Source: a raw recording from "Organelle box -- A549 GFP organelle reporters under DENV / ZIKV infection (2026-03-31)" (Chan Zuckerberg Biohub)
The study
Live A549 human lung adenocarcinoma cells, each well carrying one GFP-tagged organelle marker, were imaged in 3D on a spinning-disk confocal every 6 h: two uninfected wells, one Dengue-infected and one Zika-infected. The collection allows organelles and cell shape to be compared across conditions; nobody chose this field for what it shows, and it may be uneventful.

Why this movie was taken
It is one of 9 fields from the Zika well (D2) with this marker. Left: GFP-tagged TOMM20, marking the mitochondrial outer membrane, as a maximum projection that may not span the full cell depth (gamma 0.7, fixed contrast; brightest parts may saturate). Right: label-free phase, one plane, reconstructed from brightfield. Scale 0.352 µm per pixel. Four frames, at 0, 6, 12 and 18 h after the first; filming began a few hours after virus was added (exact delay and dose not given). No channel reports which cells are infected. Cells can move, divide or detach unseen between frames. Bleaching, drift and focus are uncorrected. Fields of one well may overlap and are not independent replicates.

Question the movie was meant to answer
In a well given Zika virus, do the mitochondrial network, cell shape or cell number change over 18 h, and if so how, compared with uninfected and Dengue wells?

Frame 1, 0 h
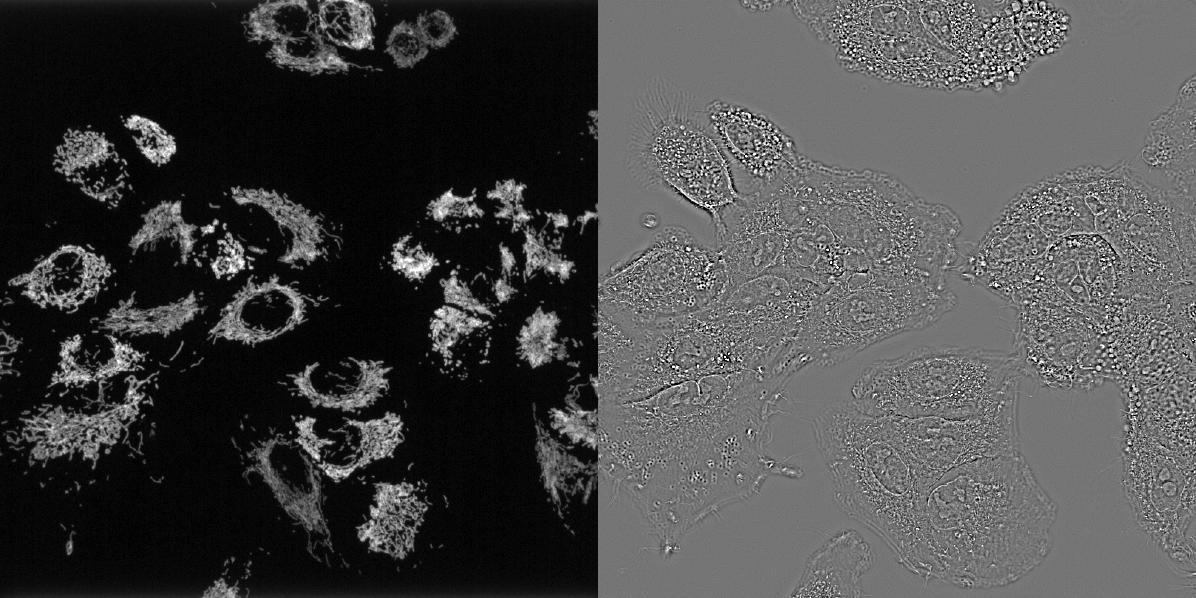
These A549 lung carcinoma cells grow as flat epithelial islands with bare substrate between them, and each carries mitochondria that continually fuse, divide and travel along microtubules. TOMM20, a receptor of the outer-membrane protein import complex, outlines these organelles but does not report their membrane potential or respiration. Zika replicates on remodelled ER membranes, which contact mitochondria. In other work, flaviviruses have shifted the fission-fusion balance in either direction depending on virus and cell type, and Zika can cause vacuolation and death. The experiment asks whether such changes emerge here.

At this first time point, a few hours after virus addition, most cells are spread and attached. Many keep tubular mitochondria in rings or crescents around a dark nucleus, with single tubules reaching outward, as in the central cells. Others, especially in the island beside them, hold short rods and dots in compact clusters, so network states already differ between neighbours. One compact cell at an island's edge trails fine retraction fibres, suggesting it has recently pulled in its margin, and a broad, thin cell contains scattered vesicles. Infection could contribute, but cell cycle, stress and ordinary heterogeneity could produce the same mix, and nothing identifies infected cells. This frame is therefore a baseline within the Zika well, not an uninfected one.

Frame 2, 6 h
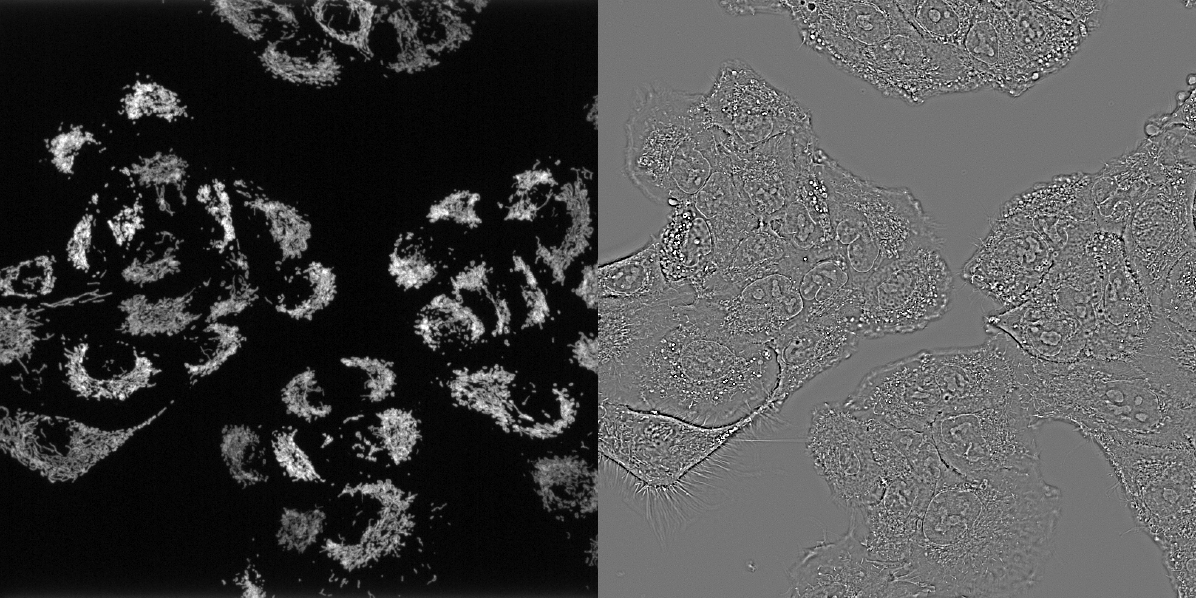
The islands remain attached and their cells keep rearranging, without widespread rounding or vacuolation. The lower group has now joined the right island, as its cells spread across the gap that separated them. The two compact cells at the left island's outer edge appear to have flattened into it, so their earlier contraction was probably reversible; in the upper island, two small, rounded neighbours have also given way to spread cells, possibly daughters re-spreading after mitosis. The left and lower islands now hold more, smaller mitochondrial clusters, which fits division, though migration could contribute and no mitosis was caught.

Mitochondria in many cells have gathered into dense caps or crescents on one side of the nucleus, where several earlier networks formed rings. Microtubule motors probably reposition them as cells crowd and repolarise; uninfected wells of this experiment contain the same caps, so they need no virus. Network states still differ: short pieces fill some compact cells, while a cell on the left island's lower margin has pulled in, trailing retraction fibres, and carries long tubules aligned into its tapering extension. TOMM20 therefore shows redistribution more clearly than a uniform shift toward fission or fusion.

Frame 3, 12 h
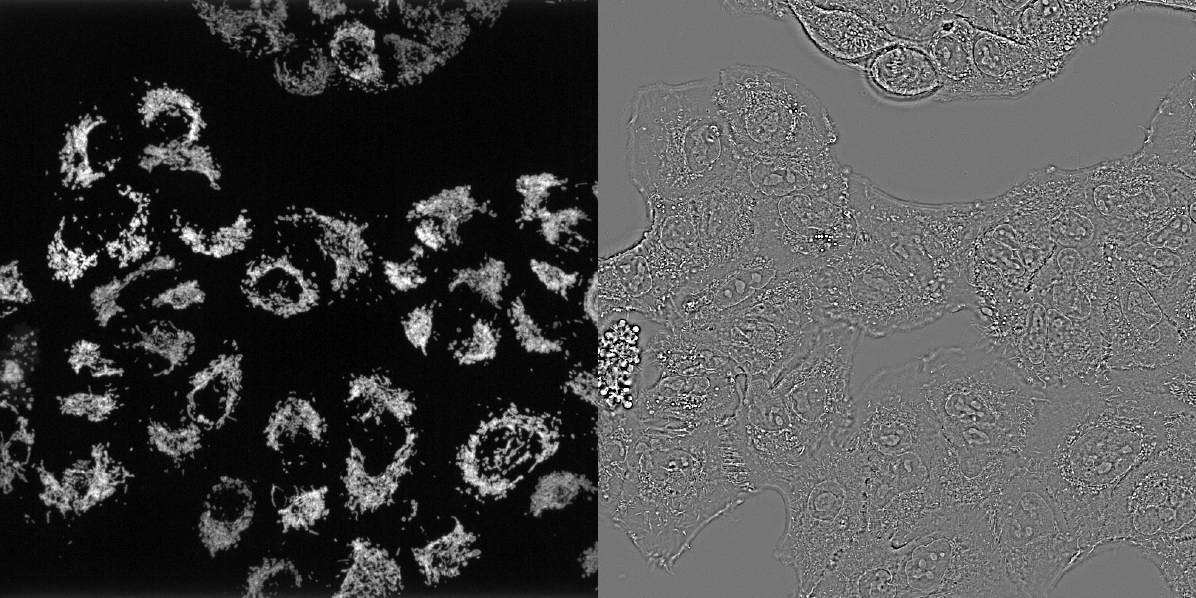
The left, right and lower cell groups have joined into one sheet: cells from the left island now bridge to the right one and meet the lower group, leaving a small enclosed opening between them. The upper island is still separate, with a broad band of bare substrate below it. Migration and spreading, probably with division, drive this closure, so most cells keep their adhesion and motility in the Zika well.

One cell at the left edge has broken into a cluster of round blebs with faint, blurred TOMM20, probably apoptotic; a clear zone crossed by fine fibres beside it suggests it has pulled away from its neighbours. A single death cannot be attributed to virus. At the upper island's margin one cell has rounded up beside a second, thickened neighbour. The rounded cell may be entering mitosis or detaching, but its mitochondria still form tubules around a dark, nucleus-sized space, so it is probably not yet in full mitosis.

Mitochondria encircle the nucleus in several cells, including a broad one in the right island, so one-sided caps are not a uniform endpoint. Short rods and small hollow loops are common, and the upper island's tubules look more broken up and dimmer. Local fission could explain this, although depth sampling could contribute, and uninfected wells also contain short, plump mitochondria. The tapered cell with long tubules is no longer identifiable, so its fate is unknown.

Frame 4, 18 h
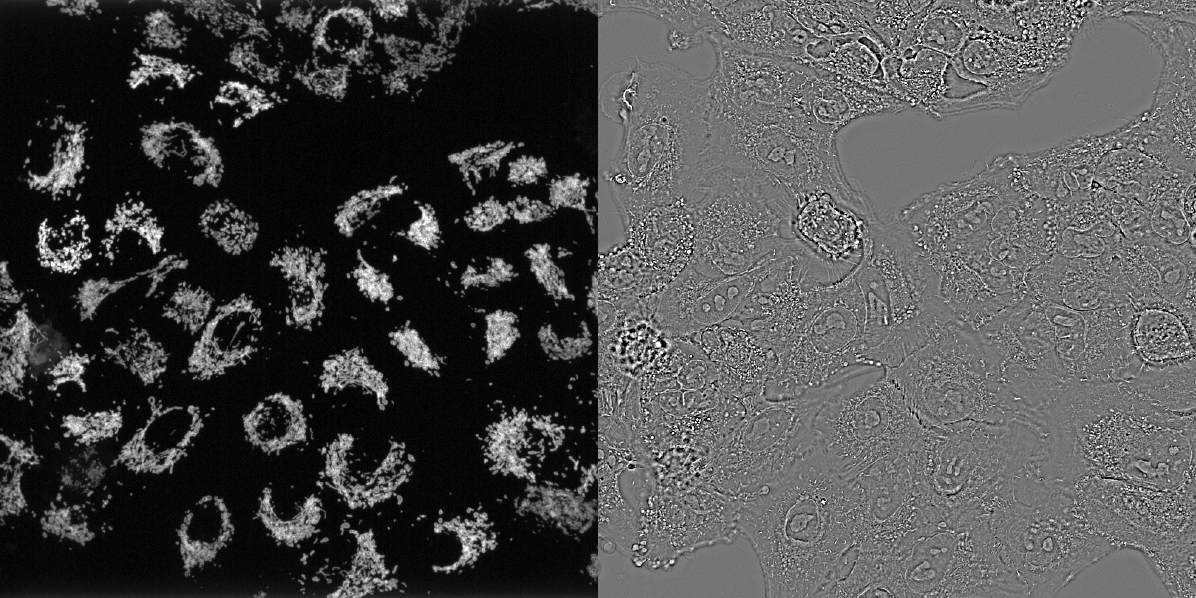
The left island now joins the upper one and the opening above the lower cells has shrunk to a slit, so adhesion and spreading still outweigh loss at 18 h. Cells cover nearly nine-tenths of the field, against roughly two-thirds at the start, although a wide gap remains between the upper and right islands. The rounded cell at the upper island's margin is gone; re-spreading or division could explain that. Smooth, clear spaces now separate some of the cells there, probably clefts between contracted neighbours, though large vacuoles are possible.

A newly rounded cell near the centre holds evenly dispersed mitochondrial dots. This fits mitosis, when Drp1-driven fission helps share mitochondria between daughters, but its blebbed rim and retraction fibres leave early detachment or death possible without a chromatin marker. A second cell, at the right edge, has also rounded but keeps its mitochondria in a crescent. The blebbed cell has probably condensed into the granular remains that now lie out of focus over other cells' territory, and a second granular patch below, with faint, diffuse TOMM20, may be another dying cell or shed debris. Similar rounding and granular remains occur in an uninfected well.

Plump short rods and hollow loops fill many clusters, and the broad right-hand cell's ring appears replaced by a lopsided, fragmented network. Other cells keep long tubules, however. Mitochondria in uninfected wells also become somewhat shorter or plumper over these hours, so crowding or culture and imaging conditions could produce much of the change without Zika.

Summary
A549 cells grow as epithelial islands that spread, migrate and probably divide until they meet, while motors, fission and fusion reshape their mitochondria. At 0 h, separate islands held mixed networks: tubular rings and crescents around some nuclei, short rods in others. By 6 h, the lower group had joined the right island, compact cells at the left island's edge had probably re-spread, and many networks had gathered into caps beside the nucleus. By 12 h, the left island had joined them too, and TOMM20 marked more, generally smaller clusters than at 0 h, which fits division plus migration into the field. One cell at the left edge had blebbed, probably by apoptosis. By 18 h, the upper island had joined, and cells covered nearly nine-tenths of the field, up from roughly two-thirds. The blebbed cell had probably become granular remains, a second possible dying cell or debris patch lay below it, and a newly rounded central cell carried dispersed mitochondria, either in mitosis or detaching. Short, plump mitochondria were common at 12 and 18 h, yet rings and tubules persisted. The sheet therefore kept growing while its mitochondria were repositioned and, in some cells, probably fragmented.

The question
This field changes, but three uninfected fields and one Dengue field change in much the same way, so it gives no clear sign of a Zika effect within 18 h. Among mitochondria lying free of the dense clusters, the median length-to-width ratio falls from about 1.8 to 1.6, and width rises only slightly. A second Zika field does the same; the uninfected fields end at about 1.6 to 1.7, one after a similar fall, and the Dengue field stays near 1.7 to 1.8. The Zika values are at most slightly lower, and one or two fields per well cannot separate that from variation between fields. One-sided caps also occur without virus. Cell shape changes mainly through spreading and crowding, without widespread rounding or vacuolation, and an uninfected field also contains rounded cells and granular remains. The number of mitochondrial clusters, a rough guide to cell number, rises by more than half between 0 and 12 h and little after; most uninfected fields gain clusters too, and all gain cover. Weak early damage is plausible biologically: normal A549 cells kept their confluency through six days of low-dose Zika infection, protected by RIG-I signalling (PMC7349056), whereas mitochondrial fragmentation was reported at 24 h in neural cells (PMC7785723). No infected cell is identified here, so an effect confined to a few cells would be missed.

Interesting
1. Neighbouring cells in the left island differ sharply at 18 h: one holds a ring of plump, separate mitochondria, while others nearby keep finer networks. This could mark infection, local stress or an early death programme, but a similar compact cell was already present at 0 h and plump clusters occur in uninfected wells. I am fairly sure of the difference, unsure of the cause. Staining the same cells for Zika envelope protein or dsRNA, with a membrane-potential dye and cytochrome c, would separate these.

2. One-sided mitochondrial caps become common at 6 h, as cells begin to crowd, but rings still occur at 12 and 18 h, and uninfected cells form the same caps. Capping therefore probably follows centrosome position and cell polarity rather than virus. Confidence is moderate. Imaging microtubules and centrosomes at matched densities, with and without virus, would test it.

3. At 12 h a clear zone with fine fibres borders the blebbed cell; by 18 h spread cells occupy that area and the granular remains lie out of focus over them. Neighbours may have closed in beneath the dying cell and lifted it out, or it may simply have detached. Confidence is low at 6 h intervals. Imaging every few minutes with actin and caspase-3 reporters would show whether they extrude or engulf it.

